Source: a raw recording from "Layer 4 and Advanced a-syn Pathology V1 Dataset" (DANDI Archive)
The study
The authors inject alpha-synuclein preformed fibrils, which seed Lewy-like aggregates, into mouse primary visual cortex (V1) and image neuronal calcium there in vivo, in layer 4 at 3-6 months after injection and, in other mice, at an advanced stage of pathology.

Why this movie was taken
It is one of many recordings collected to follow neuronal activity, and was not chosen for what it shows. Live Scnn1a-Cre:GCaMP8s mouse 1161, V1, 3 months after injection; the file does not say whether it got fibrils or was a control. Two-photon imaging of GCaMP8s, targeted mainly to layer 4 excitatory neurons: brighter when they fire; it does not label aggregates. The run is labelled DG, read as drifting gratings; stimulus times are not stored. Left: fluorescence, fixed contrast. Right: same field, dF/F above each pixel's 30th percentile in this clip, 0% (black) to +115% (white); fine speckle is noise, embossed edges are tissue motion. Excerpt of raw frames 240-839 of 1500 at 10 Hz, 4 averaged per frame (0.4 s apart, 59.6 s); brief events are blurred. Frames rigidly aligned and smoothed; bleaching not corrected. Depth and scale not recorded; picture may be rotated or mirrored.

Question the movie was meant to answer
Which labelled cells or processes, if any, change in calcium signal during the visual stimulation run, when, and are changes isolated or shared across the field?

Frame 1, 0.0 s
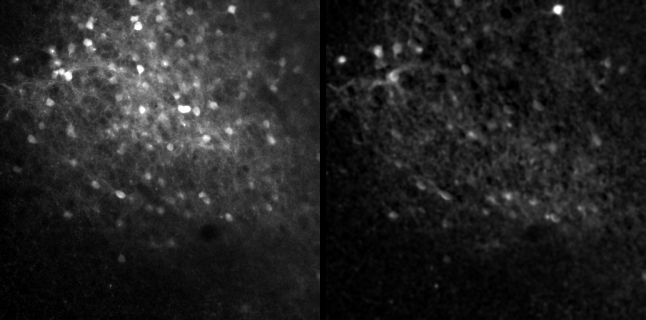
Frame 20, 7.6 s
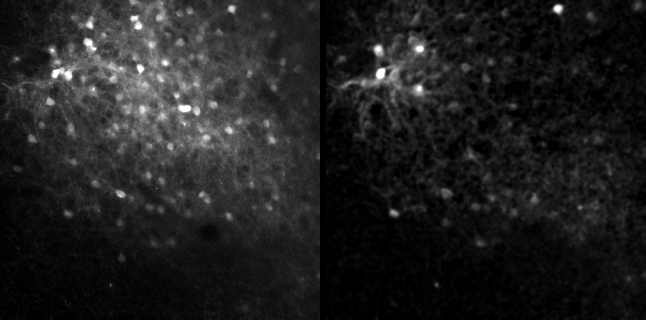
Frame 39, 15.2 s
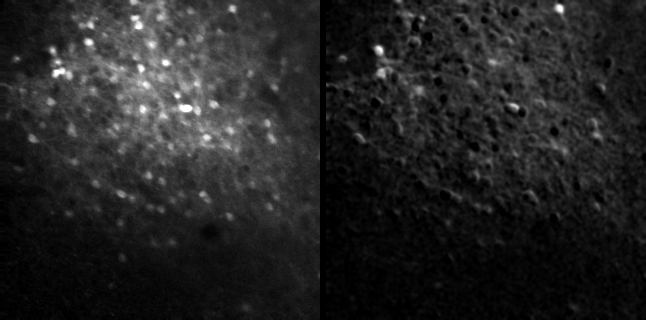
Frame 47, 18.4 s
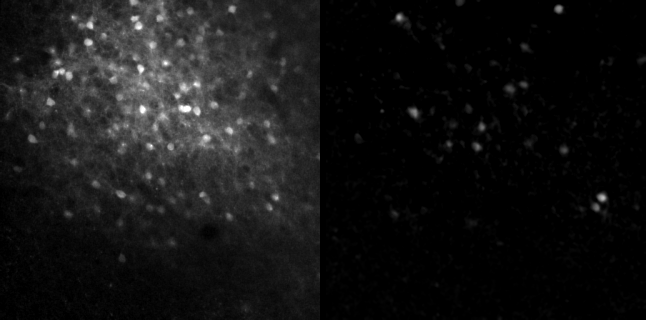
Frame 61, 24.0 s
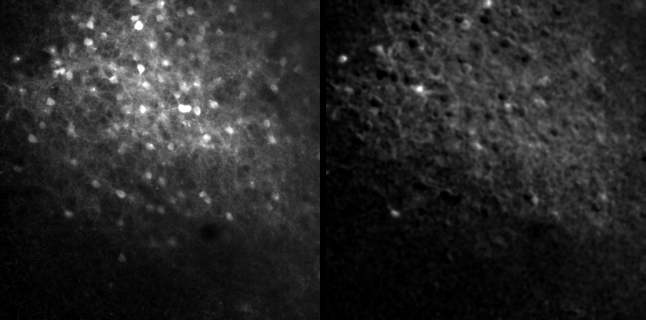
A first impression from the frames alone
One neuron holds raised calcium for about 17 s across several shared cycles, then fades smoothly. Frames show this soma raised from the first frame through field-wide lows (2.4, 6.8, 13.6 s). It then declines smoothly from nearly 60% at 18.4 s to about 17% by 21.6 s, and does not return strongly. GCaMP8s normally decays in well under a few seconds after firing stops, so a plateau this long implies sustained firing, impaired calcium clearance or a depolarised cell. It does not reset on the 4 s beat as the neuropil does. A link to synuclein is only speculative, because treatment is unknown.

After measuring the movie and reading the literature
One neuron stays bright for 17 seconds
In a mouse's visual cortex one nerve cell was already bright when the clip began, stayed bright for about 17 seconds while its neighbours flickered, and then faded over a few seconds, most likely because it kept firing and then stopped, although firing itself was not recorded.

What was not tested comes first. Spikes, voltage, stimulus times and behaviour are absent, and treatment is unknown, so the cause of this event is inferred.

What is seen: one soma near the top right of the field is bright when the clip opens and stays so for about 17 s. The dF/F panel clips, so I used the fluorescence panel, which does not. After neuropil correction the signal sags from about 1.2 to 0.9 dF/F, then falls from 16.8 s to near zero by 26 s. It stays high through field-wide lows. Neighbouring structure is unchanged across the fade, so focus or drift is not the reason. The onset precedes the clip, so 17 s is a lower bound.

Apparent bursts on the plateau are mostly motion blur: stable cells dim in the same frames. The leftover 4 s ripple, 2-3% of brightness, is below the 5-11% of other active cells, but stable cells give 3.7%, so it is not distinguishable from noise. Averaging to 0.4 s and a compressive indicator may also hide bursts.

The length is extreme but continuous with other episodes. It is 1 of 212 active regions in six movies to reach 17 s; 8 reach 10 s. None of the five other movies has one as long, and three have regions at 10-16 s.

The fade is slow for its own field: 3.1 s, second slowest of 32 declines there, where the median is 1.2 s. Across all movies 20 of 143 declines are slower. Slow clearance is therefore possible, but a 3 s decay cannot alone hold a 17 s plateau, and tapering firing would fade in the same way.

The ending coincides with a shared lull. The mean of 55 other active regions fell to zero, more than in any of 5000 circular shifts, and 6 of 8 regions active just before went quiet. Yet that 6-of-8 fraction is matched in 5 of 32 time windows, and the cell outlasted earlier field lows, so one coincidence in one cell is suggestive only.

I favour sustained firing that then stopped or tapered (about 65%), then an intrinsic depolarised state (15%) and slow clearance (12%). A synuclein link cannot be tested. The nearest paper I opened, in fibril-seeded mice, found transient kinetics unaltered (PMC8643497); what remains here is a single long episode. The source paper was not found. The raw 10 Hz recording before the clip would show the onset and whether discrete events underlie the plateau.

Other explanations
1) Slow calcium clearance (about 12%). Test: same end-anchored 75%-to-1/e decay in all cells. For: 3.1 s is the second slowest of 32 declines in its own movie (median 1.2 s, 95th percentile 2.8 s), so it is unusual there; also slower than the fits of three cells that fell in the same period (1.65, 1.84, 2.63 s) and than published jGCaMP8 kinetics. Against: 20 of 143 declines across the movies are slower (median 1.6, 75th 2.6, 90th 3.4 s), 9 of 52 among those of level 0.6 or more. A 3 s decay cannot alone hold 17 s. Tapering firing gives the same curve. This can be neither shown nor excluded without spikes.
2) Intrinsic depolarised or plateau state (about 15%). For: weak beat, smooth top. Untested without voltage; a steady synaptic drive or indicator compression looks the same.
3) Synuclein-related cause: not testable, as treatment is unknown and aggregates are unlabelled. It would be an upstream cause of the above, so no separate share is given.
4) Artefact (about 3%): focus or drift tested and not supported; bleaching would not spare neighbours. Motion blur explains most of the dips, not the plateau. Remaining few percent: other causes, such as an unusual cell type or an unhealthy cell.

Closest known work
Nearest opened: PMC8643497 (passages), cortical two-photon imaging in striatal fibril-seeded mice. Same: fibril seeding, somatic calcium kinetics in vivo. Differs: S1, 9 months, isolated transients, slower indicator; decay unaltered. Left as new: only this one long episode in a layer 4-targeted cell, in a mouse of unknown treatment.
PMC3491088 (tried, not openable; known only through PMC8643497): slower calcium decay in synuclein-overexpressing transgenics.
PMC10060165 (passages): jGCaMP8 in V1; grating responses rise and decay rapidly, 8s slower than 8f (median half-decay 84 ms), saturating at fewer spikes than jGCaMP7. Not 17 s plateaus.
PMC5686812 (passages): abnormally long dendritic transients in an Alzheimer's mouse. Similar idea; different disease, compartment and cortex.
PMC11630621 (passages): muscarinic plateau potentials with firing for several seconds in prefrontal slices; a possible mechanism, not in vivo.

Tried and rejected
A burst reading of the jumps at 7.2, 10.8 and 12.0 s was dropped after the blur control. The 5.87 s automated decay was replaced because its start threshold fell on the sagging plateau; the end-anchored value is 3.1 s. My earlier statement that the decay was not exceptional was too strong: in its own movie it is second slowest of 32. Right-panel values were not used for the plateau because they clip. The 10.7 s fit on frames 42-51 alone is unconstrained. A field shift or loss of focus was tested and rejected.
Processing: the clip start truncates the onset, so 17 s is a lower bound. Averaging four frames (0.4 s) can hide brief bursts and smooth the top, but cannot create a 17 s rise or a 3 s decay. The per-pixel baseline sets dF/F scale, not the shape; the raw left panel shows the same trace. Rigid alignment leaves in-frame blur, which made the dips. The dataset paper was not found.

